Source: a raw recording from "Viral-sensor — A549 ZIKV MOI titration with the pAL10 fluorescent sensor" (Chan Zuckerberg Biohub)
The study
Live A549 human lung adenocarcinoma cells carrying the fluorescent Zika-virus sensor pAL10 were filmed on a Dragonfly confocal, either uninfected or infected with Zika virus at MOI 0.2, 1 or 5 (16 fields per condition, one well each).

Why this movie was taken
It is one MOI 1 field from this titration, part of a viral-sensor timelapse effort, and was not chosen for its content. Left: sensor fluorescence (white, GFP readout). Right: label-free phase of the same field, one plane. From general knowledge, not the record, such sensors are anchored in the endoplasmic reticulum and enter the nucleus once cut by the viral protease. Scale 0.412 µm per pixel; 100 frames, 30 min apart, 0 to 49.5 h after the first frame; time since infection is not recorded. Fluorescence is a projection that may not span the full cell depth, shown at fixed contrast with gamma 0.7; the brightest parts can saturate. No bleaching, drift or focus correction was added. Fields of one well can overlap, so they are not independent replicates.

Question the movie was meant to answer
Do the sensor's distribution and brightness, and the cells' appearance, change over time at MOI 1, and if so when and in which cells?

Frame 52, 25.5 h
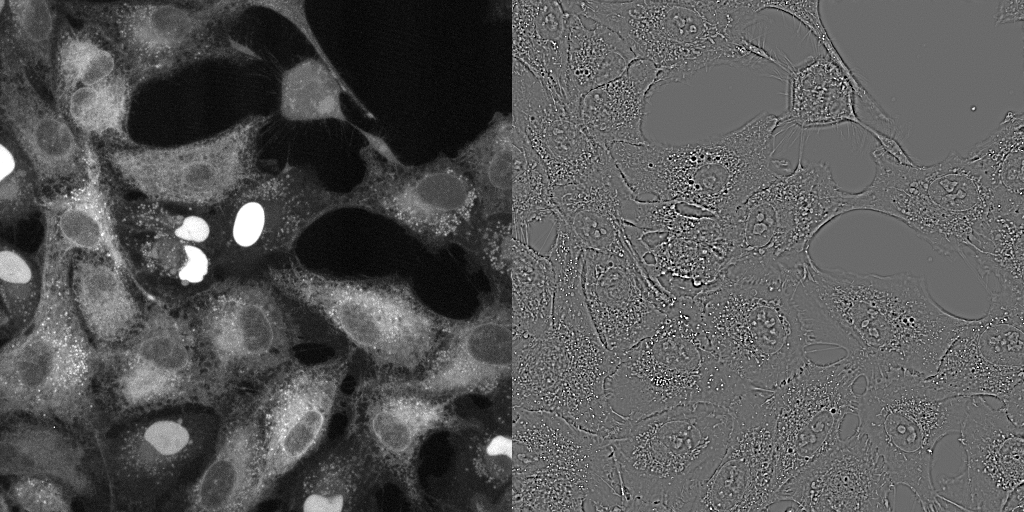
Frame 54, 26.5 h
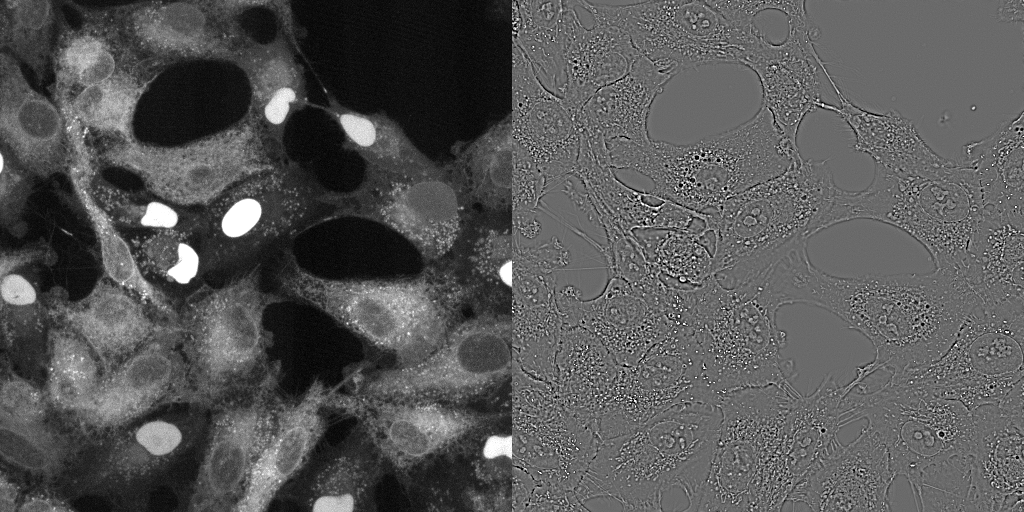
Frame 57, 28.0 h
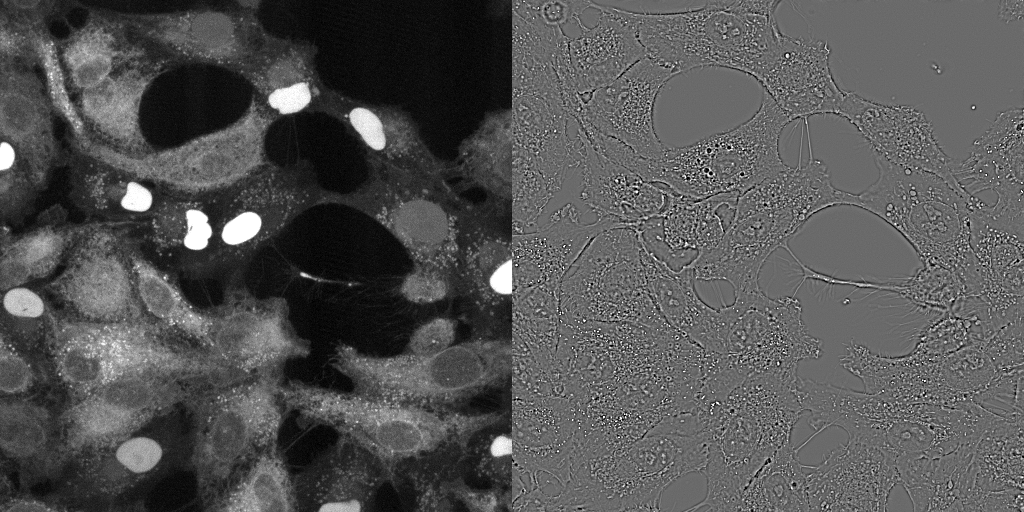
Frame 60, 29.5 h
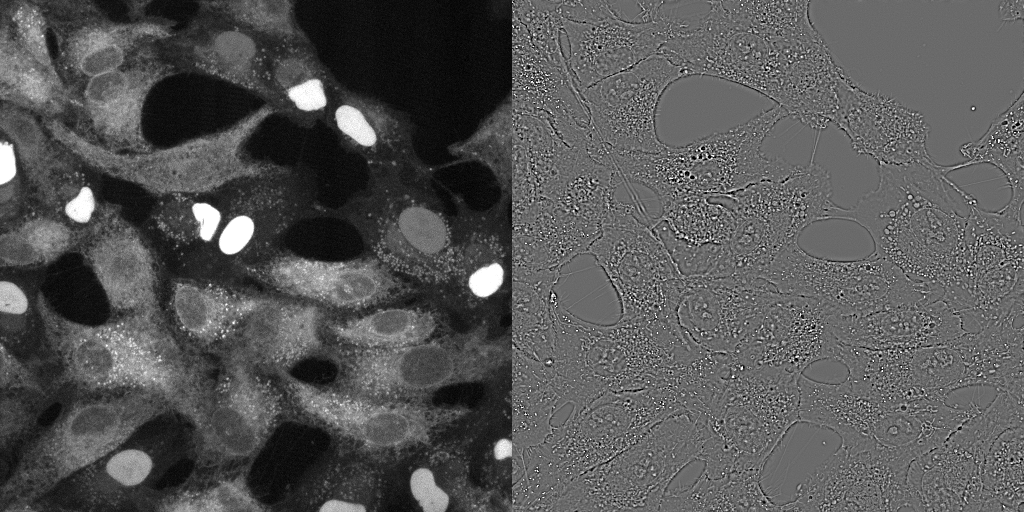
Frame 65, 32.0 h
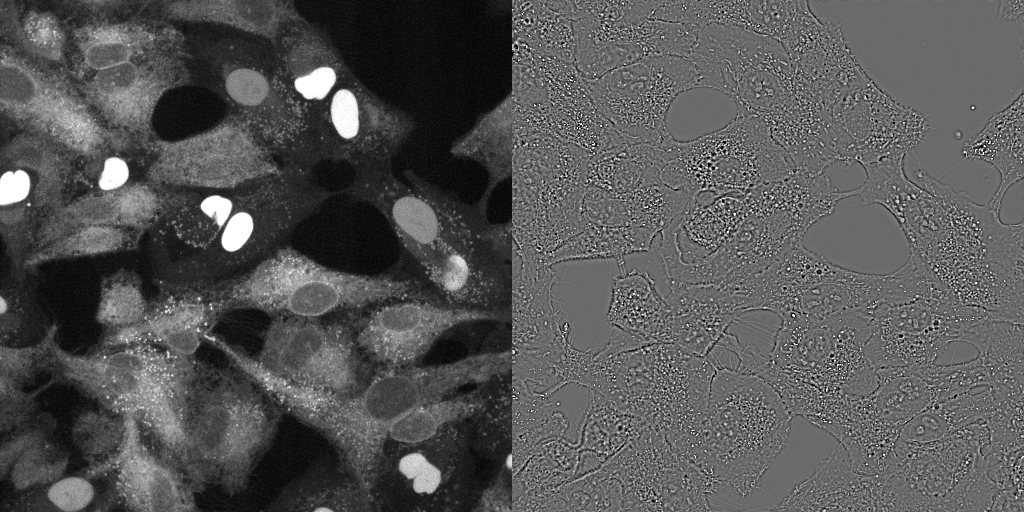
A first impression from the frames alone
In two converted cells from different waves, a hazy juxtanuclear zone edged by puncta forms and the nucleus becomes notched or cupped. Seen: the lower daughter's nucleus cups a rounded dim mass ringed by puncta and becomes strongly lobed before the cell dies at 33 h. From about 39.5 h the late responder also has a diffuse zone beside its nucleus with puncta around it, and its nucleus is notched on that side by 48-49.5 h. Known: Zika gathers ER and cytoskeleton into perinuclear replication compartments in other cells. Inference: a replication-associated compartment may push puncta outward and indent the nucleus. A centrosome or Golgi hollow, or general cytoplasmic retraction, could do the same.

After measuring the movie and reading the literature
Dented nuclei beside a hazy zone, mock too
Two of two named Zika-infected cells show a hazy patch edged by bright dots beside a nucleus that becomes dented, but similar patches and dented nuclei also occur in uninfected cells, so this movie cannot say whether the virus causes the dent.

First, what is missing. The claim that a viral compartment indents the nucleus needs matched dent counts in mock cells, division-matched controls, depth data, and markers or a perturbation. None was done; the last three kinds of data are not in the archive movies I had.

What is seen. Both named cells behave as described (2 of 2). In the lower daughter a rounded haze edged by puncta sits in the hollow of its nucleus; solidity falls from 0.96 at frame 48 to 0.87 at frames 53-54, and the rounded cell is gone by frame 67. In the late responder a slit opens on the zone side at frames 97-100, 4.5-6 px deep where measured.

Timing corrections. The daughter's mother had the haze with puncta before dividing at frames 40-43. The late responder had it by frames 71-73, as its nucleus began to fill. The zone therefore precedes the dent in both, and is not shown to form because of conversion.

Repeats. A second MOI 1 field clearly repeats it, a third partly, and the MOI 0.2 field shows no clear cup: 1 clear of 3 infected movies opened, with fields of one well not independent. Across 43 bright-nucleus tracks, 25 had median solidity of at least 0.96, so lasting dents are not the rule.

Mock. One uninfected cell shows an arc of puncta round a haze, and 4 hand-picked nuclei in that movie are indented towards bright ER. This weakens specificity without settling it: the elements were in different cells, no denominator was counted, and the mock dents look shallower.

Explanation. I favour an ordinary centrosome-Golgi-ER zone with the nucleus moulded to it (55%, inferred). Against me: the late cell had no recent division, one notch came before division, one division left a convex daughter, and dents face the puncta side in 15 of 20 tracks, which suits the first reader (with puncta not assigned to cells). A replication compartment remains a real rival (25%). Projection of a tilted nucleus or a thicker rounded cell could produce part of the daughter's appearance and is not excluded (8%).

Literature. The nearest paper I opened, PMC13288479, already reports one-sided, aggresome-like ZIKV replication clusters in A549; PMC10754076 reports perinuclear ER concentration live. What remains is a live time course of nuclear denting in two cells, of unproven viral origin.

Verdict: observation real, cause untested, specificity to infection unproven.

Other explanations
(1) Viral replication compartment or aggresome at the microtubule-organising centre indenting the nucleus, about 25%. FOR: published one-sided clustering in ZIKV-infected A549 (PMC13288479); zone size falls in the published 50-300 um2 range (PMC10754076); infected dents look deeper; main dents face the puncta side (within 90 degrees) in 15 of 20 bright-nucleus tracks with at least 8 measured frames, although puncta were not assigned to cells. AGAINST: both elements in mock; zone before or at conversion; zone without cup; uninfected comparison regions in PMC10754076 have similar fractional area.
(2) Post-mitotic or prelethal nuclear reshaping alone, about 12%. FOR: nuclear-bright bodies and lobed nuclei after division, rounding, area loss with the late notch. AGAINST: the daughter was nearly convex for about 1 h first; not all post-division nuclei stay dented.
(3) Projection or thickness effect, about 8%. The archive's projection may not span the cell depth. A tilted or folded nucleus could project as a cup, and a rounding cell could look hazy merely because it is thicker; this applies most to the rounded daughter after frame 52, which also touches a neighbour's nucleus from about frame 58. AGAINST: many consecutive frames, and a narrow slit in 4 consecutive frames. No z-stack was available, so this is not excluded. Gamma and saturation alter brightness more than outline; main-cell values used fractional thresholds. No temporal averaging or spliced frames were noticed, but this was not separately tested.

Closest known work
Nearest: PMC13288479 (opened, passages only): ZIKV and WNV in A549; replication vesicles cluster on one side of the nucleus at the MTOC in an aggresome-like mass with a vimentin cage, by 24-30 hpi. Same: cell line, virus, one-sided perinuclear mass. Differs: fixed cells with markers; no nuclear cupping or puncta ring in the passages I read.
PMC10754076 (opened, passages): live super-resolution imaging of ZIKV-concentrated ER in perinuclear compartments of 50-300 um2, with similar-area perinuclear regions in uninfected cells. Differs: ER marker plus NS-protein and dsRNA staining; no nuclear notch in the passages read.
PMC5850402 (opened, passages): NLS-GFP protease reporter for ZIKV, nuclear entry timed to death. Differs: no zone or notch in the passages read.
PMC9640912, PMC12968617, PMC4350100: abstracts only, not opened.
Left as new: only the live time course of the dent in 2 cells, without proof that it is viral.

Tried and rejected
Dent-versus-puncta direction: 15 of 20 tracks with at least 8 measured dent frames lie below 90 degrees, 5 above; leans towards the first reader, but puncta include neighbours' and tracks are not certain cells. My earlier use of 22 degrees for the late responder is withdrawn: most of its dent frames were 70-80, where the segmenter merged the bright zone with the nucleus, not the late slit. Shape over all tracks: median solidity at least 0.96 in 25 of 43 bright-nucleus tracks (main 7/15, other MOI 1 fields 5/10 and 10/15, MOI 0.2 3/3), so most converted nuclei are not lastingly dented; no equivalent mock value exists. Mock automatic segmentation discarded because mock nuclei are dark. Phase mitosis finder: no discrimination. Radial profiles other than main frame 54: badly centred, not used. ROI ratios rough. Not run: matched blind dent counts in mock, division-matched controls, z-stack check, viral and organelle markers, drug tests.

